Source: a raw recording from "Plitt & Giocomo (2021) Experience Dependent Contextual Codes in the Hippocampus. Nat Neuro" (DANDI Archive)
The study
Head-fixed mice run virtual linear tracks whose appearance blends between two extremes (morph 0 to 1) while hippocampal CA1 is imaged by two-photon microscopy through an implanted cannula. Groups differ in which morphs they trained on; the authors ask how prior experience shapes CA1 coding of position and context.

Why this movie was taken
It is one of many sessions collected to compare groups, not chosen for its content. Male mouse F2 (CaMKII-cre, AAV1-CAG-FLEX-GCaMP6f) is in the frequent morph group, shown all morphs equally often. GCaMP6f in excitatory neurons of the pyramidal layer brightens as calcium rises. Left: fluorescence. Right: same field, rise above each pixel's clip median divided by local noise; active cells are bright spots, fine speckle is noise. 140 frames over 44.95 s, about 0.32 s apart (5 raw frames averaged, then smoothed over neighbouring frames, pixels binned 2x2, rigidly aligned); brief events are blurred and sustained signal is suppressed on the right. Scale not recorded. Lap 65 ends at 0.1 s; lap 66 (morph 0.75) 2.8-20.4 s; lap 67 (morph 0.5) from 23.1 s. Rewards 11.0 s (242 cm), 34.9 s (304 cm). Licking 10.3-12.5, 29.8-36.4, 38.9-45.0 s. Speed is low near 10-12 s and after 34 s, about zero from 38 s.

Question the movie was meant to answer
Which cells brighten, when, and does this relate to position, lap, reward or running?

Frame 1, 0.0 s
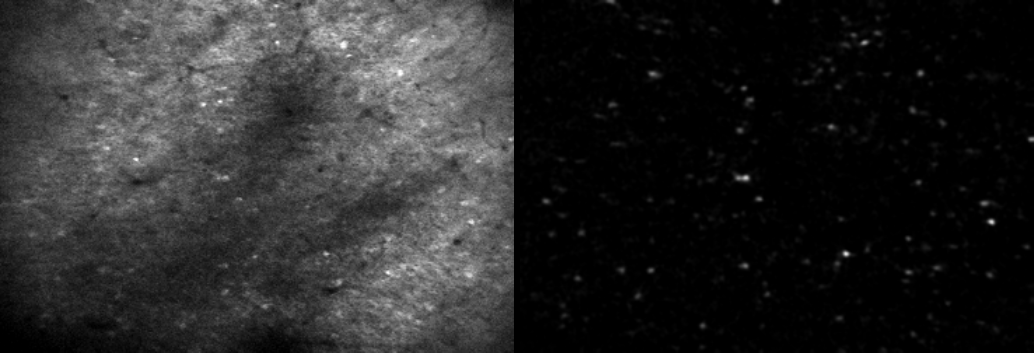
Pyramidal neurons of CA1 are packed in a thin sheet, and here those expressing GCaMP6f report the calcium that enters when they fire, particularly in bursts. Each receives CA3 and entorhinal input and is restrained by local interneurons, which the Cre-dependent label should leave largely dark. In other work, many of these neurons act as place cells, firing at one stretch of a track, and the active set can change, or remap, when the surroundings change. This mouse has met all the morphs equally often, so the coming laps at morph 0.75 and then 0.5 sample how its CA1 treats intermediate environments, with running, reward and stopping superimposed.

At this moment the mouse is finishing lap 65, and activity is sparse: a scattered minority of cells stands above its own median, including two touching spots near the middle of the field, while most of the labelled layer is quiet. The active cells form no single patch, consistent with CA1's weak anatomical ordering of place fields. Dark branching gaps are probably blood vessels, and the broad dim bands probably places where the curved layer leaves the focal plane, so silence there is uninformative. One frame cannot say whether these cells signal track end, context or residual calcium from earlier firing.

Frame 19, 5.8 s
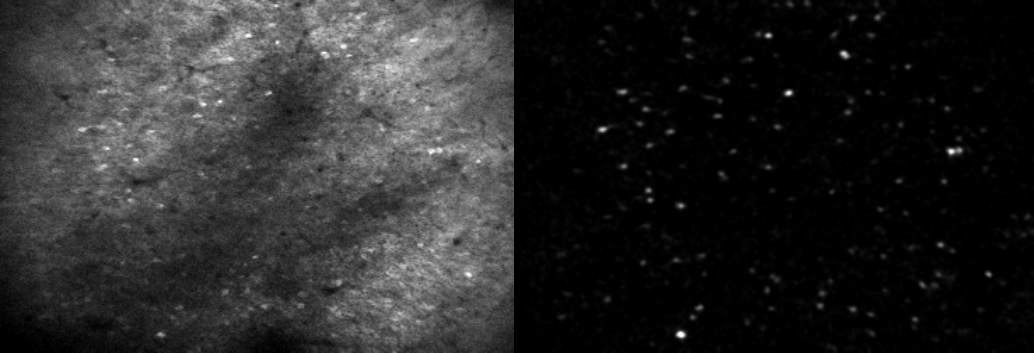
CA1 is handing activity from one small set of pyramidal neurons to another as the mouse leaves lap 65 and runs into lap 66. The two touching cells mid-field fade by 1.9 s, consistent with GCaMP6f calcium clearing after firing stops. Between laps, other scattered cells rise, including one near the lower right that stays bright until about 3.9 s. A close pair beside the dark patch is faint at 1.9 s, peaks near the lap start at 2.9 s, then dims over about two seconds. By 5.8 s a largely different set is active, including a pair at right and several cells at left.

Such turnover is what place cells with successive fields would produce, each probably driven briefly by CA3 and entorhinal input while inhibition keeps the rest quiet. Cells rising before 2.8 s could instead signal the between-lap period, or the change of scene. One pass cannot separate position from elapsed time or morph; the start of lap 67 offers a partial test.

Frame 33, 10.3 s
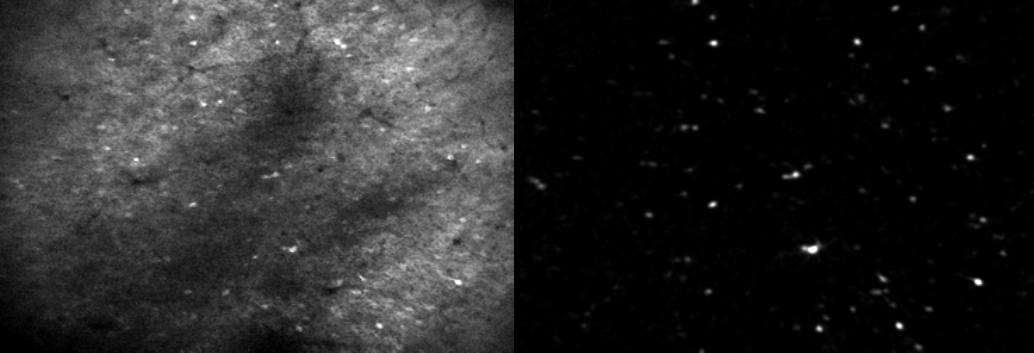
CA1 keeps passing activity between small sets of pyramidal neurons through mid-lap, and a new set rises as the mouse slows and begins to lick. The pair at right fades by about 7.4 s, while a cell near the bottom edge stays bright until about 8.1 s and is much weaker by 8.7 s. A lower-right cell is bright from 7.4 s onward, which suggests renewed firing across a longer stretch of track rather than one slowly clearing transient. A touching pair near mid-field is bright by 9.7 s, and below it a cell, or two in contact, goes from faint to the strongest signal by 10.3 s, probably through a burst.

These late rises precede the 11.0 s reward, so delivery cannot have triggered them. They could mark a location, reward expectation, slowing or licking. Neighbouring cells do not brighten with them, which argues against tissue movement and against a layer-wide arousal effect. Lap 67's reward is elsewhere, at 304 cm, so it can help separate place from approach.

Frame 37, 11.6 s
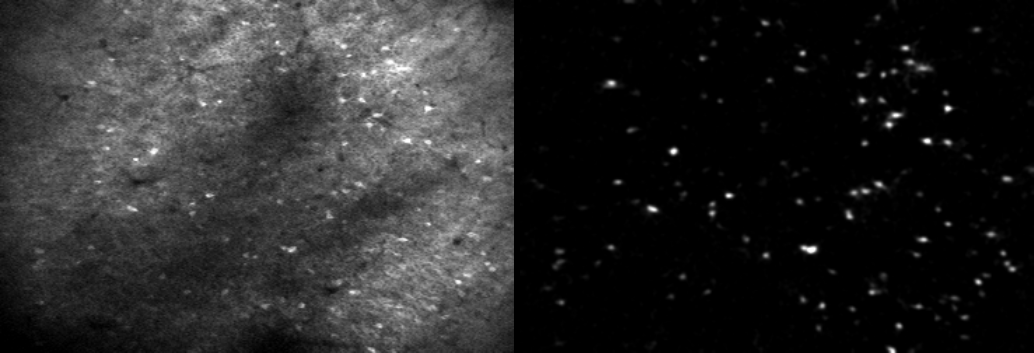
CA1 changes from passing activity among small sets of cells to recruiting many at once, just after the 11.0 s reward while the mouse licks and waits, its recorded position 242 cm at both 11.0 and 12.0 s. More than a dozen scattered pyramidal neurons, mostly dim at 11.0 s and concentrated at upper right and right of centre, rise together by 11.3 s and strengthen by 11.6 s; a few at left join them.

Such near-synchrony in a nearly motionless mouse fits a shared drive better than successive place fields. In other work, CA3 bursts trigger sharp-wave ripples when animals pause at reward, so a ripple-associated burst is plausible, but calcium cannot show ripples. Reward-related cells or licking could also contribute. A focal shift is an unlikely cause despite the local clustering, because vessels and steadily glowing tissue between the active cells hardly change.

Not every cell follows reward: one at right brightens by 10.7 s, before delivery, while the touching mid-field pair fades by 11.0 s. The strong cell below stays bright, suggesting continued firing across the approach and reward.

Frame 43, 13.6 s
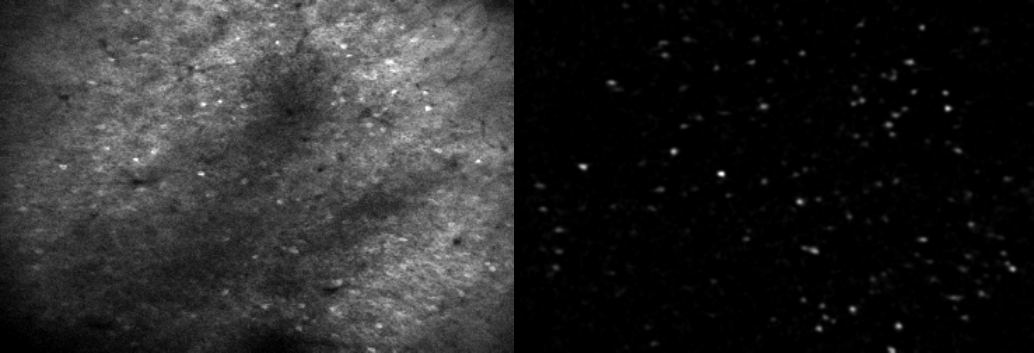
CA1 is letting the post-reward recruitment lapse and returning to sparse activity as licking ends at 12.5 s and the mouse leaves its slow phase. Most cells at upper right and right of centre are brightest around 11.6-12.3 s, then dim over the next 1.5 s, as expected if shared firing stopped and GCaMP6f calcium cleared. They do not fade in step: some at right weaken by 12.6 s while a close neighbour stays bright to 13.6 s, which argues further against a focal shift.

The recruitment was also not one volley. A mid-field cell is faint at 11.6 s, peaks at 12.3-12.6 s and fades by 13.3 s; another just to its right, already bright at 11.3 s, sinks by 11.6-12.3 s and rises to a second peak at 12.9-13.3 s, which a single burst cannot produce. The strong cell active since the approach declines only slowly until 12.9 s, so it probably fired well beyond delivery. Repeated bursts during the pause would produce this pattern. By 13.6 s two isolated cells at left lead, possibly place cells resuming their sequence, though one pass cannot show that.

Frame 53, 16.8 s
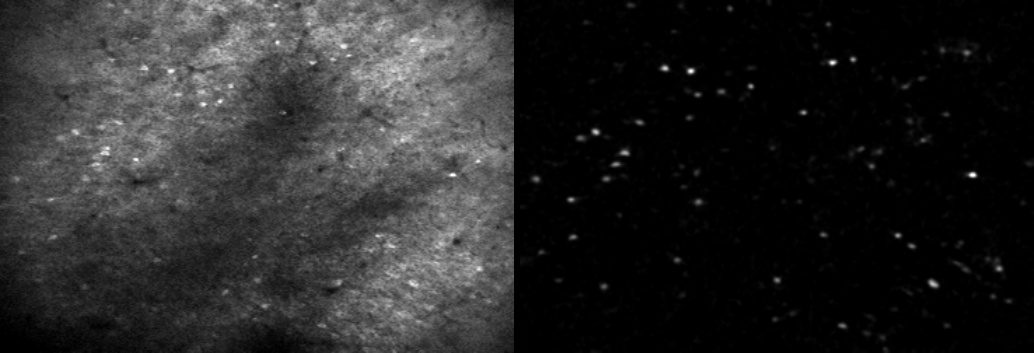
CA1 is again passing activity between small sets of pyramidal neurons as the mouse runs on past the reward site, and the post-reward group does not re-form. The two left cells leading at 13.6 s dim by 14.2 s, so their turn was short. A neighbour peaks near 14.6 s, while a cell right of centre is bright from 14.6 to 15.2 s and then weakens as a lower-right cell becomes the strongest at 15.8-16.2 s. By 16.8 s that cell is dimming, and another at right, nearly silent at 16.2 s, has risen sharply along with pairs near the top and upper left.

These staggered rises, unlike the near-synchronous recruitment at 11.3 s, fit individual cells entering place fields, each probably pushed into bursting by its own inputs. Time since reward could give the same order. Lap 67 can help separate them: the mouse should cross this stretch beyond 242 cm partly before its reward at 304 cm, though the morph also differs.

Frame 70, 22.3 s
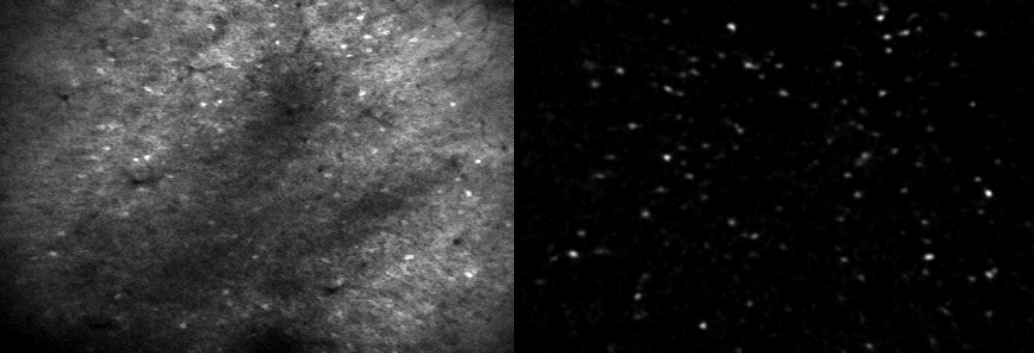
CA1 carries its sequence through the end of lap 66 and keeps going between laps with a new set of cells. The cell at right that rose sharply at 16.8 s is weaker by 17.8 s, when a mid-field cell, one right of centre and several near the top lead. By 18.8 s most of these have dimmed, while a cell left of centre and another near the top, above the dark patch, become strongest and stay bright at 19.4 s. They part company after that: the left-of-centre cell is mostly gone by lap end at 20.4 s, whereas the upper one holds its plateau until then and fades by 21.3 s. The plateau suggests renewed firing over the last stretch of track, roughly 390-440 cm. Two cells at lower right take over as the lap closes, one from 19.1 s and one from 19.7 s.

A lower-left cell, already climbing at 20.4 s, peaks between laps at about 21.0 s, and its close neighbour brightens as it dims at 22.0-22.3 s, when many scattered cells are modestly active. Pyramidal firing therefore does not need the lap itself: self-motion, elapsed time or expectation of the next start could drive it. There is no repeat of the abrupt recruitment seen after reward.

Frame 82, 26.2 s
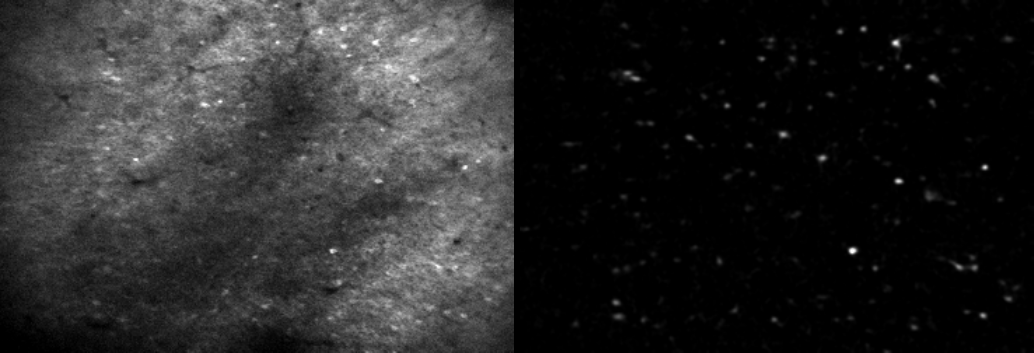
CA1 concentrates activity in a small group of pyramidal neurons around the start of lap 67, then passes it to other cells as the mouse runs into the track. Two left-hand cells, already active at 22.3 s, strengthen by 23.0 s, and a touching pair right of centre rises from faint. Another cell near the top joins briefly at 23.6 s. Most of this group dims by 24.3-24.6 s, and only weak traces of the pair remain at 24.9 s.

The rises begin before the 23.1 s start, so position on the track alone cannot explain them; expectation or the between-lap period could. They are not a repeat of the lap-66 start: the close pair that led then lies elsewhere, beside the dark patch, and stays silent now.

A right-hand cell leads around 24.9-25.2 s, then a lower cell right of centre, rising by 25.5 s, becomes strongest by 26.2 s. This staggered handover again fits place fields. The right-hand cell is not one of the pair active at 5.8 s at a similar place in lap 66; that pair stays silent here. Some cells thus fail to return from one lap to the next, whether because the morph changed from 0.75 to 0.5 or because they skip laps.

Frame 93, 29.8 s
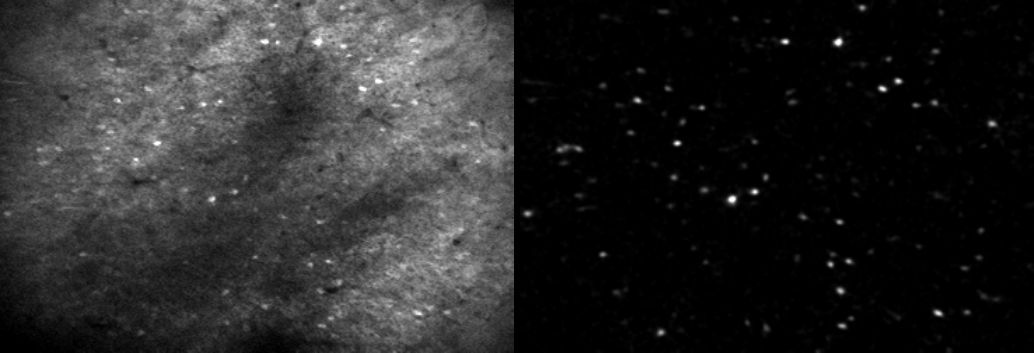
CA1 keeps handing activity between small sets of pyramidal neurons as the mouse runs deeper into lap 67. The lower cell that led at 26.2 s is weak by 26.8 s, when several scattered cells flash briefly, led by one near the top and one at upper left, with another right of centre. After a dimmer spell near 27.5 s, a dispersed group strengthens at 28.5 s. Most of its members soon weaken, but one left-hand cell stays bright to 29.8 s, suggesting longer firing.

The handover then reaches a mid-field pair. The right-hand member brightens first, by 29.1 s, before its neighbour overtakes it to become one of the strongest signals at 29.8 s. A cell near the top also jumps between 29.1 and 29.8 s, probably through a burst, and one low in the field, right of centre, is rising.

Licking starts at 29.8 s, about five seconds before reward. The pair's rise began before that, so it could reflect position or reward expectation rather than licking; the timing of the top and low cells fits either. Lap 66 also recruited mid-field cells around lick onset, but those were different cells and they stay silent here, so lick onset does not call up one fixed set.

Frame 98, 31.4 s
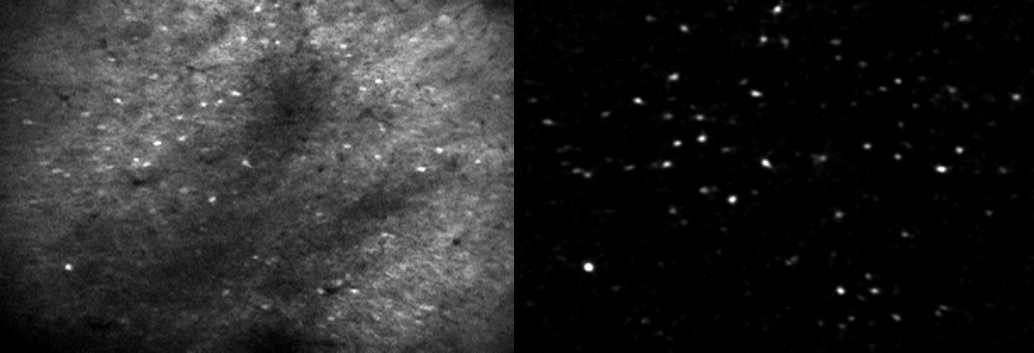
CA1 turns over its active set while the mouse licks ahead of reward, so licking alone does not set when each pyramidal neuron fires. The low cell right of centre that began rising at lick onset becomes the strongest signal by 30.4 s and weakens only slowly; it is the best candidate for a lick-linked response, though position would serve as well. In the mid-field group, the right-hand cell fades by 31.0 s and a third cell to the left peaks around 30.4-30.7 s before dimming. The brightest member persists to 31.4 s, suggesting continued firing. The top cell that jumped earlier is nearly gone by 31.0 s.

Replacements arrive one after another. A lower-left cell, silent at 30.1 s, is faint at 30.4 s and the strongest signal by 31.0 s, probably through repeated bursts. Two cells at right are bright by 30.7 s. One of them was in the pair that fired about 100 cm along lap 66; it now fires near 205 cm, so it does not mark one fixed place. A cell left of centre rises only at 31.4 s.

Many scattered cells are now active, but the staggered rises fit successive place fields or reward expectation better than a single shared volley like that after 11.0 s. At 31.4 s the mouse is at about 225 cm, still short of lap 66's reward position at 242 cm.

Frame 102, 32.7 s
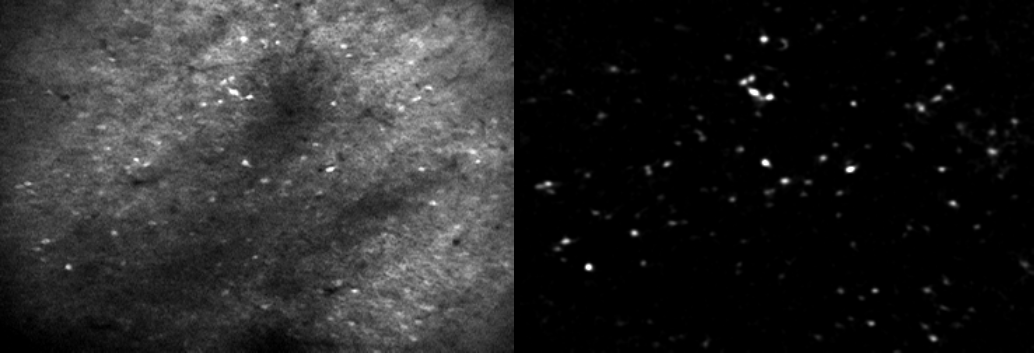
CA1 turns over again while licking continues, this time with several of the newly active pyramidal neurons lying side by side at the edge of the dark patch. One cell there is already bright at 31.4 s; its upper-left neighbour strengthens by 32.0 s, a cell to its right becomes bright by 32.3 s and another at the top of the group by 32.7 s. Separate fields reached in quick succession could produce this order, as could shared local input. A recent two-photon study of freely moving mice found no clustering of CA1 place cells by field location [PMC12933062], so chance is a strong alternative.

The mouse passes 242 cm, lap 66's reward position, at about 32.1 s, but the cells that led the approach there on lap 66 stay silent. Those cells therefore carried neither that place on every lap nor licking before reward in general.

Elsewhere, several left-of-centre cells dim, as do the two at right bright since 30.7 s, while a cell right of centre goes from nearly silent to very bright by 32.3-32.7 s. Another mid-field cell, up since 31.4 s, stays bright and the lower-left cell persists more weakly, consistent with longer firing or slower calcium clearance.

All this precedes the 34.9 s reward, so delivery cannot explain it; position or expectation could.

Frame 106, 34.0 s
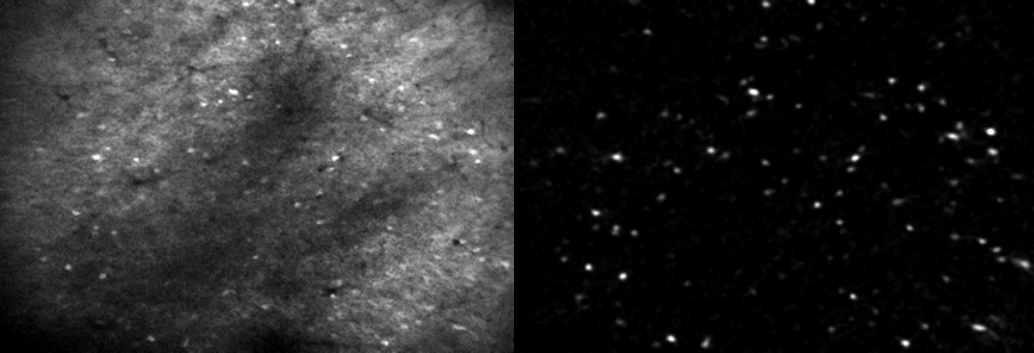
CA1 hands activity to another set of pyramidal neurons as the mouse, still licking, nears the 34.9 s reward. Beside the dark patch, most of the clustered cells weaken while one stays bright to 34.0 s; this uneven decay favours separate firing over a shared focal shift. The tapering mid-field cell fades too. Right of centre, the very bright cell dims as its close upper neighbour rises from 33.3 s.

The clearest recruitment is at right: one cell goes from faint at 32.7 s to very bright by 33.3 s, probably through bursts, above a neighbour that was already active. A faint branching signal nearby strengthens by 33.3 s and is weaker by 34.0 s, possibly calcium in dendrites. Cells near the lower-right edge follow by 33.6 s, and a left-hand cell jumps only at 34.0 s.

These staggered rises precede both reward and the reported slow phase, so position or expectation remain likelier drivers than delivery or stopping.

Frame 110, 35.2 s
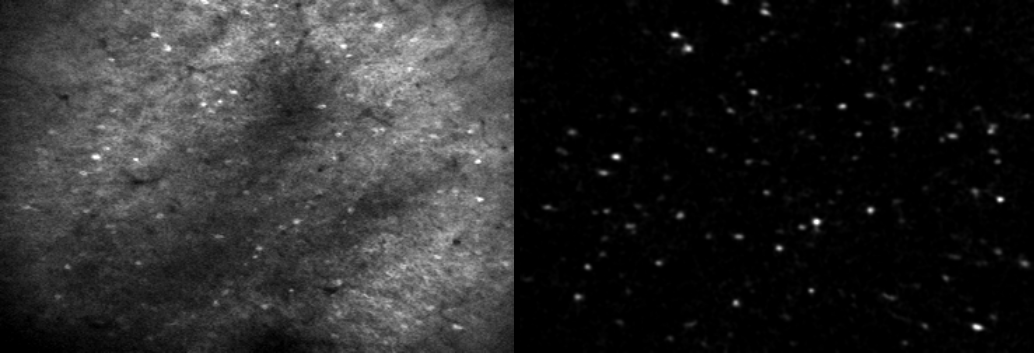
CA1 moves to yet another small set of pyramidal neurons as the mouse slows and the 34.9 s reward arrives, without the broad recruitment that followed the lap-66 reward. By 35.2 s, about the same delay at which more than a dozen cells had risen together then, overall activity is sparser than at 34.0 s, although the mouse has again halted at the reward, here at 304 cm. Reward plus slowing therefore does not reliably trigger that response at this latency; a later one remains possible.

The cells leading at right fade gradually, while one below them goes from faint at 34.0 s to very bright by 34.6 s and is already declining at 35.2 s, as one burst just before delivery would leave it. A lower-left cell peaks near 34.6 s. Right of centre, one cell is rising by 34.9 s and becomes very bright at 35.2 s.

The best candidates for a reward response are two close upper-left cells, barely visible at 34.9 s and bright together at 35.2 s. They could equally mark position or slowing, and frame smoothing blurs their onset.

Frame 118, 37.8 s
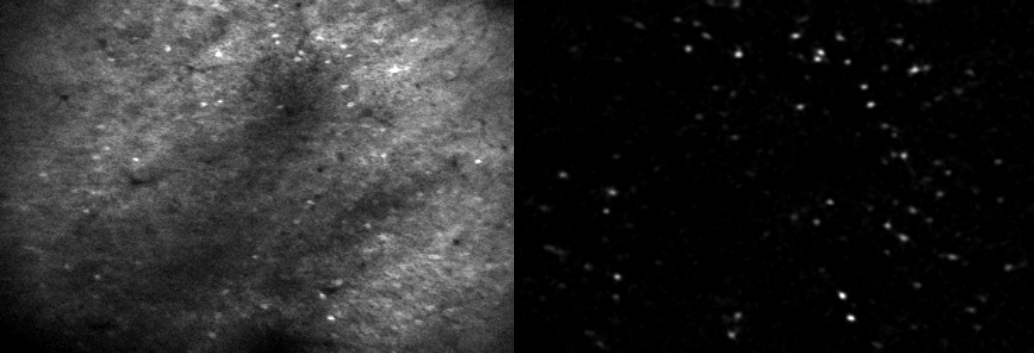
CA1 first falls nearly quiet after the 34.9 s reward, then recruits scattered pyramidal neurons as the mouse creeps its last few centimetres and stops. The two upper-left cells peak together by 35.6 s but part by 36.2 s, one fading while the other holds on. The strong cell right of centre declines slowly, and its close neighbour jumps between 35.6 and 36.2 s, probably through a burst. Few other cells are active at 36.2-36.5 s, just after the mouse has stood at the 304 cm reward for about a second, so halting with reward is not enough to recruit the layer.

Recruitment builds from 36.9 s, while the mouse edges from 304 to 311 cm. By 37.5 s cells near the top and right have risen, and two lower-right cells, one leading the other, become the strongest. More join above the dark patch by 37.8 s. This is a later response than lap 66's, and more gradual, coming two to three seconds after reward. Licking ended at 36.4 s, so licking cannot be sustaining it. Ripple-associated bursts as the mouse settles are plausible, as is delayed reward signalling; a focal shift is less likely, since the tissue between active cells looks unchanged.

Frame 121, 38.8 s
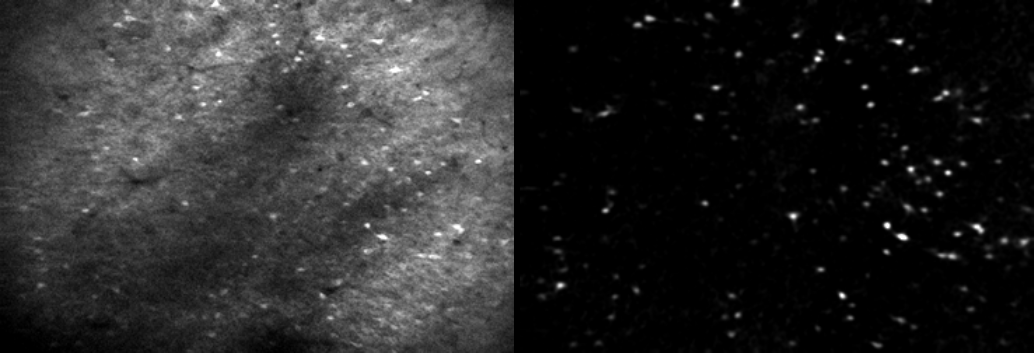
CA1 widens its recruitment as the mouse becomes stationary at 311 cm, with more pyramidal neurons joining in steps while many earlier ones stay bright. Right of centre, two close cells jump from dim to the strongest signals between 37.8 and 38.2 s, probably through bursts, and hold to 38.8 s; a cell at the top edge rises with them. A looser group at right builds over the next frames, and by 38.8 s many more cells toward the right edge have brightened, with others at upper left and lower left.

Accumulation without handover, and with no running, argues against successive place fields. Repeated ripple-associated bursts during immobility would fit, each adding cells before calcium clears. Not every cell follows: of the two lower-right leaders, the lower is fading by 38.2 s while the upper persists.

The cause of the last step is less secure, because licking resumes at 38.9 s, within reach of the smoothing. Tissue motion is not a good explanation: vessels keep their depth and place and steadily glowing cells keep their brightness, and the stretched signals at upper left look like a real process between two cells.

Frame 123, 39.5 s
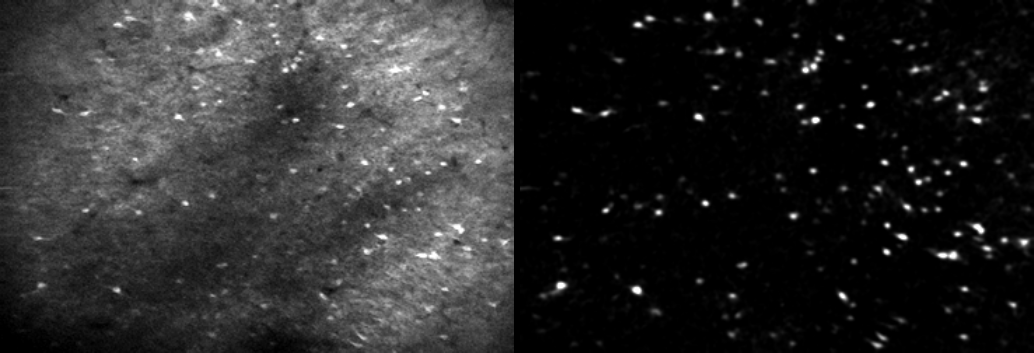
CA1 reaches its broadest recruitment so far, with dozens of pyramidal neurons active across the layer while the mouse stays still and begins licking again. The main step falls between 38.8 and 39.1 s: two upper-left cells, apparently joined by a thin curved process, brighten along with a lower-left cell, one beside the dark patch and several at right. By 39.5 s more have joined, including close neighbours above the dark patch, while most earlier cells persist.

Near-synchrony across distant parts of the layer suggests a population burst, plausibly linked to sharp-wave ripples, added to calcium left from earlier ones. Licking resumed at 38.9 s, but the long lick bout before reward brought only staggered turnover, so licking alone is an inadequate explanation. Nor is this a fixed set of reward or stopping cells: of about 45 cells recruited after lap 66's reward, at most one is active now. In other head-fixed mice, different ripple patterns recruited different CA1 assemblies [PMC9640218], so bursts with separate membership are expected.

Responses remain selective: a top-edge cell and one of the two strong cells right of centre dim as others rise. That mixture, with vessels unchanged, makes a focal shift unlikely.

